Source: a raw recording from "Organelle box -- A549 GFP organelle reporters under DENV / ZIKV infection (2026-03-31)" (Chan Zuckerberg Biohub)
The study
Live A549 human lung adenocarcinoma cells, each well carrying one GFP-tagged organelle marker, were imaged in 3D every 6 hours on a spinning-disk confocal. There were four conditions: two uninfected replicate wells, one dengue-infected and one Zika-infected. The collection lets organelles and cell appearance be compared across conditions over time.

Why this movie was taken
It is one uninfected control field, from well A4, to set beside fields of the same marker from control well B4 and dengue well C4. Left panel: GFP-tagged PEX3, a peroxisome marker, as the archive's maximum projection, which may not span the full cell depth. Right panel: label-free phase of the same field, one plane, reconstructed from brightfield. No virus was added to this well, and no channel reports infection. Scale 0.352 µm per pixel. There are only 4 frames, at 0, 6, 12 and 18 h after the first, so cells may move, divide or detach unseen between them. Fluorescence is shown with gamma 0.7 and fixed contrast; the brightest parts can saturate. Bleaching, drift and focus are not corrected.

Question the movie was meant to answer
Without virus, how do the PEX3 signal (its brightness and distribution) and the cells' number, shape and coverage compare across the four time points, if they change at all?

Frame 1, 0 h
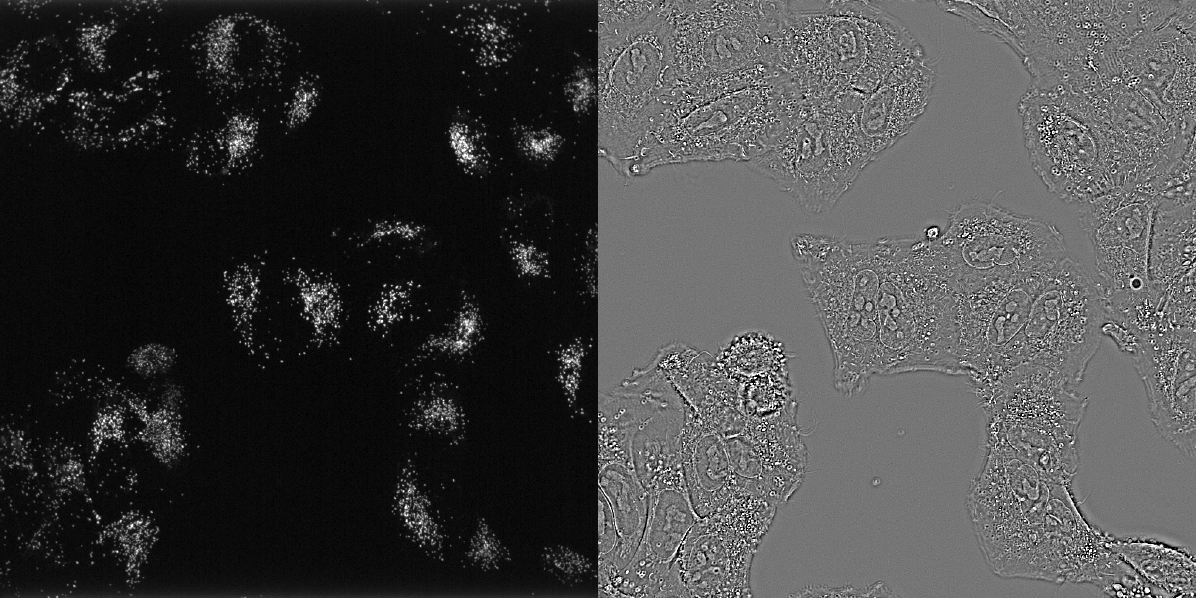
These A549 cells, an epithelial line from lung adenocarcinoma, grow as flat, adherent islands, and each bright dot is probably one peroxisome or a small cluster carrying GFP-PEX3. PEX3 sits in the peroxisomal membrane and receives PEX19, which delivers newly made membrane proteins, so the marker reports where peroxisomes are and roughly how many, not how active they are. Peroxisomes oxidise very-long-chain fatty acids, handle hydrogen peroxide and, in other work, support antiviral signalling through MAVS. Flavivirus capsid has been reported to bind PEX19 and reduce peroxisome numbers, so this virus-free well shows how much the population changes by itself.

At the start the cells are well spread and sub-confluent, with thin margins facing bare substrate, and most nuclei show clear nucleoli, as in interphase. Their peroxisomes are discrete puncta, mostly gathered on one side of the nucleus, probably by microtubule-based positioning, with fewer toward the periphery; some cells in the upper-left island spread them more widely. Two rounded, granular cells sit on the lower-left island with dimmer, blurred PEX3 signal. They may be dividing, newly divided or detaching, and their height may put them partly outside the projected depth, so the dimness need not mean fewer peroxisomes.

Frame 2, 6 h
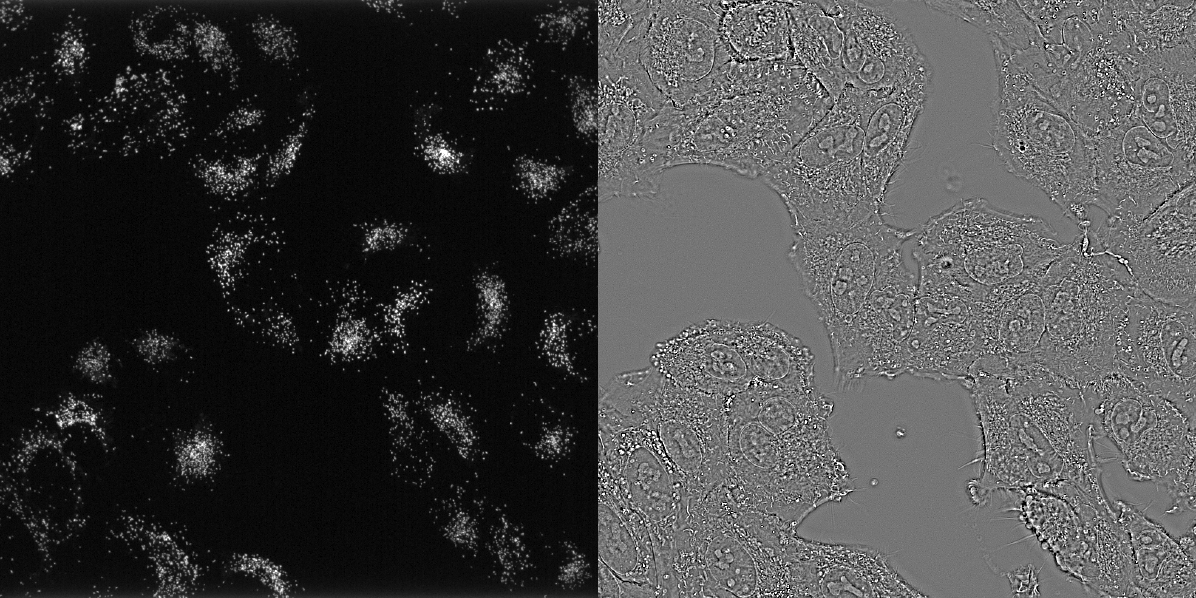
The cells have kept migrating and spreading over bare substrate, so neighbouring islands have joined: the upper-left island now touches the central one, whose narrow contact with the cells to its right has broadened. Coverage has risen from about two thirds to over three quarters of the field, through growth, movement into the field or both. Where the two rounded cells sat on the lower-left island, two nuclei with clear nucleoli now lie side by side, each with its own compact PEX3 cluster of similar signal; the outer margin is still beaded and the border between them is unclear. This favours division over detachment, although the 6 h gap leaves their identity unproven.

Another cell, at the top of the upper-left island, has rounded up within the sheet. Its nuclear outline is gone, thread-like material resembling condensed chromosomes fills its middle, and its peroxisomes form a ring around that middle, as expected if chromosomes and early spindle exclude them. Early mitosis is likely, though no DNA label proves it. At the lower right, a contracted cell with a blebbed edge holds on by retraction fibres; it keeps a loose peroxisome cluster and could be entering mitosis or retracting.

Elsewhere the peroxisomes remain discrete puncta of similar brightness. Their clusters have changed shape as cells moved, probably as microtubule arrays reorient. The cell beside the right-hand gap keeps the unusually bright cluster it already had at 0 h, which could reflect crowding in projection rather than more PEX3.

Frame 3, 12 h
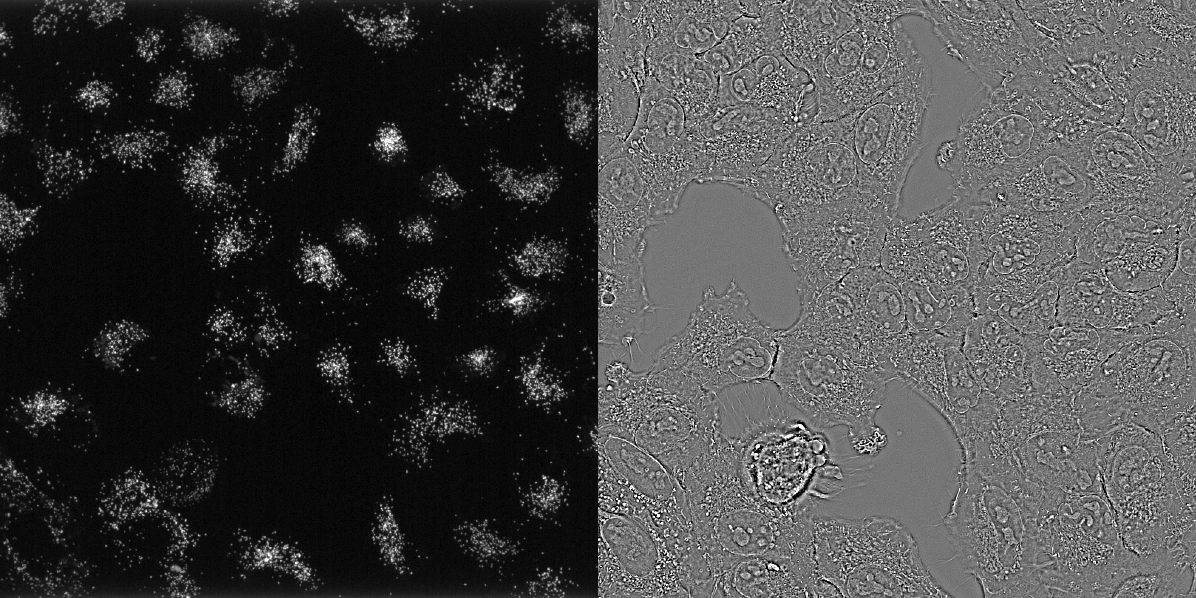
The cells have kept multiplying and spreading, and the islands are merging toward a monolayer: cells of the lower-left island now meet the central group, leaving only separate pockets of bare substrate. Many more, generally smaller cells fill the centre and right, several as neighbouring pairs with small, similar PEX3 clusters. This fits recent divisions sharing out the peroxisomes, with crowding also limiting spread; migration into the field probably contributes, and no division was caught from start to finish.

One cell beside the lower gap has rounded up, still tethered by thin retraction fibres. Its PEX3 signal is faint and scattered through the cell instead of gathered beside a nucleus, as expected if mitosis dismantles the interphase microtubule array. Mitosis is likely, but its blebbed edge leaves early death possible, and its height could dim the projection.

Elsewhere the peroxisomes remain discrete, with no general dimming. The tight, bright cluster by the right-hand gap persists, probably in the same cell, and another now appears near the right edge.

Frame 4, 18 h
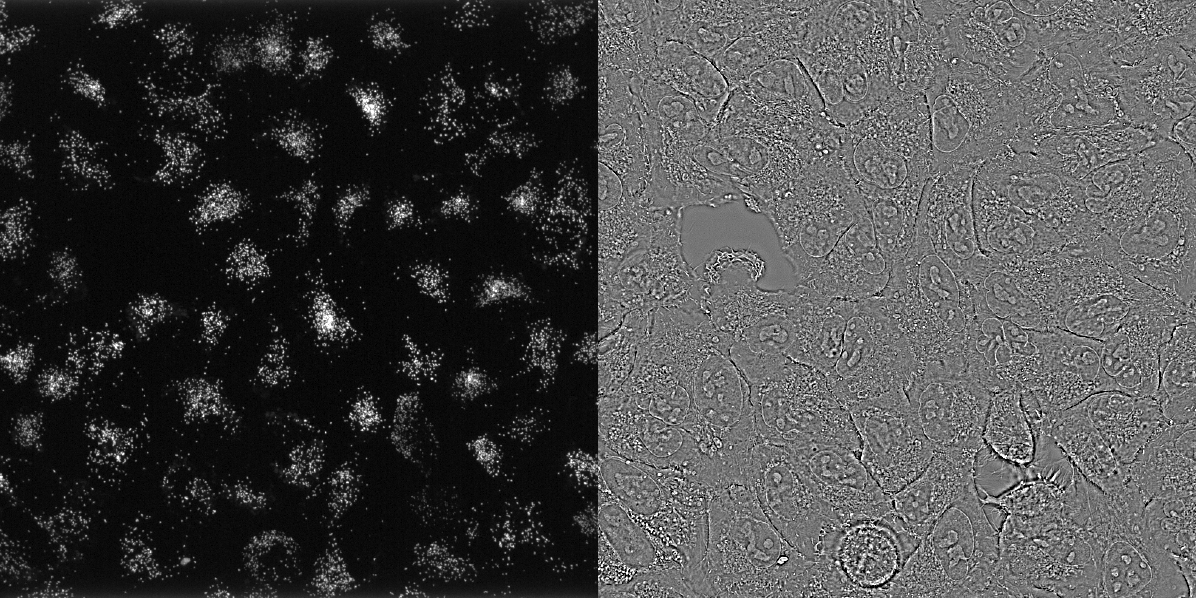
By 18 h these cells have become a nearly continuous sheet, covering about 97% of the field. They have closed the upper-right and lower gaps and shrunk the large left-centre one to a small pocket, through continued spreading and probably proliferation. Flat, nucleated cells now occupy the site of the 12 h rounded cell. This fits division, but neighbours could have moved in, so neither the daughters nor the cell's fate can be traced.

Lower in the field, a rounded cell carries faint PEX3 puncta as a rim around a dim centre, much like the ring seen at 6 h. This suggests mitosis, with the spindle and chromosomes excluding organelles. It is probably newly rounded, although it lies only about 35 µm from the 12 h cell and could conceivably be that cell displaced. At the lower right, a small opening has appeared where cells covered the substrate at 12 h: two contracted cells have pulled apart there, facing each other across retraction fibres with dim, dispersed PEX3. They may be respreading daughters or retracting neighbours, so the sheet can still open locally while it fills.

More peroxisome clusters are present because more cells are, while individual puncta stay discrete and show no general brightening or loss. Some clusters remain tight and others are loose, so this control shows substantial cell-to-cell and division-linked variation without virus, alongside rising coverage and tighter packing.

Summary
These uninfected A549 cells grow as an adherent epithelial sheet. GFP-PEX3 marks their peroxisomes, which probably sit beside the nucleus through microtubule-based positioning. At 0 h the cells form well-spread islands, and their peroxisomes lie in loose, one-sided groups, with a few cells spreading them widely. By 6 h cells have advanced over bare substrate and islands have touched. Two nuclei with separate, similar peroxisome clusters occupy the site of an earlier rounded pair, which fits division, and another rounded cell without a nuclear outline holds its peroxisomes in a ring. By 12 h the field holds more, smaller cells, several in neighbouring pairs with similar, small clusters, as if recent divisions had shared out the organelles. One rounded, blebbed cell, probably mitotic, has dispersed, faint puncta. By 18 h the sheet is nearly continuous, flat cells occupy that cell's former site, another rounded cell carries a faint peroxisome rim, and a small new opening has formed where two cells contracted. Throughout, peroxisomes remain discrete puncta. Divisions are inferred, since none was followed through the 6 h gaps.

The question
The movie answers this largely. Coverage rises from about 66% to 78, 89 and 97%. Separate PEX3 clusters, a rough stand-in for cells, rise from about 29 to 35, 46 and 58, so the number in view roughly doubles, probably through division plus migration, and covered area per cluster falls by about a quarter. Total PEX3 signal rises by about half, but per covered area it stays within about 10%, and the typical brightness of a punctum does not change. Signal per cluster drifts down by about a fifth, as smaller cells would give. Clusters tighten only slightly, if at all. Two other control fields, one from the second well, also fill in (to about 91 to 94%) with unchanged puncta brightness. True peroxisomes per cell remain unsettled, because cells were not segmented, crowded puncta merge, projection depth may be incomplete, and bright clusters can saturate.

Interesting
First, a few cells hold unusually bright peroxisome clusters. One beside the right-hand gap is bright at all four times, probably the same cell, so this looks like a lasting property of that cell, while others appear at 12 and 18 h. Stronger microtubule-based gathering, higher reporter expression or a taller cell could explain it. I am confident of the pattern, not the cause. Full-depth stacks with a centrosome marker, frequent tracking and nocodazole would separate these.

Second, cells pack more tightly, yet their peroxisome clusters shrink little: the typical distance of a punctum from its cluster centre falls only from about 7.5 to 6.8 µm, and two other control fields show no clear fall. Daughters may simply inherit fewer peroxisomes while keeping them similarly gathered; my confidence is low. Counting peroxisomes per segmented cell at several seeding densities, with and without cell-cycle arrest, would test this. It matters because infected wells may differ in density.

Third, rounded cells at 6 and 18 h keep their peroxisomes in a ring around a dim centre, while the 12 h one scatters them. The spindle and chromosomes may exclude them, helping partition them to both daughters; in HEK293 and HeLa cells mitotic peroxisomes gather at the spindle poles (PMC2633614), which these single projections cannot show. Mitosis is likely but unproven, and a limited projection could contribute. DNA and tubulin labels imaged every few minutes would test it.

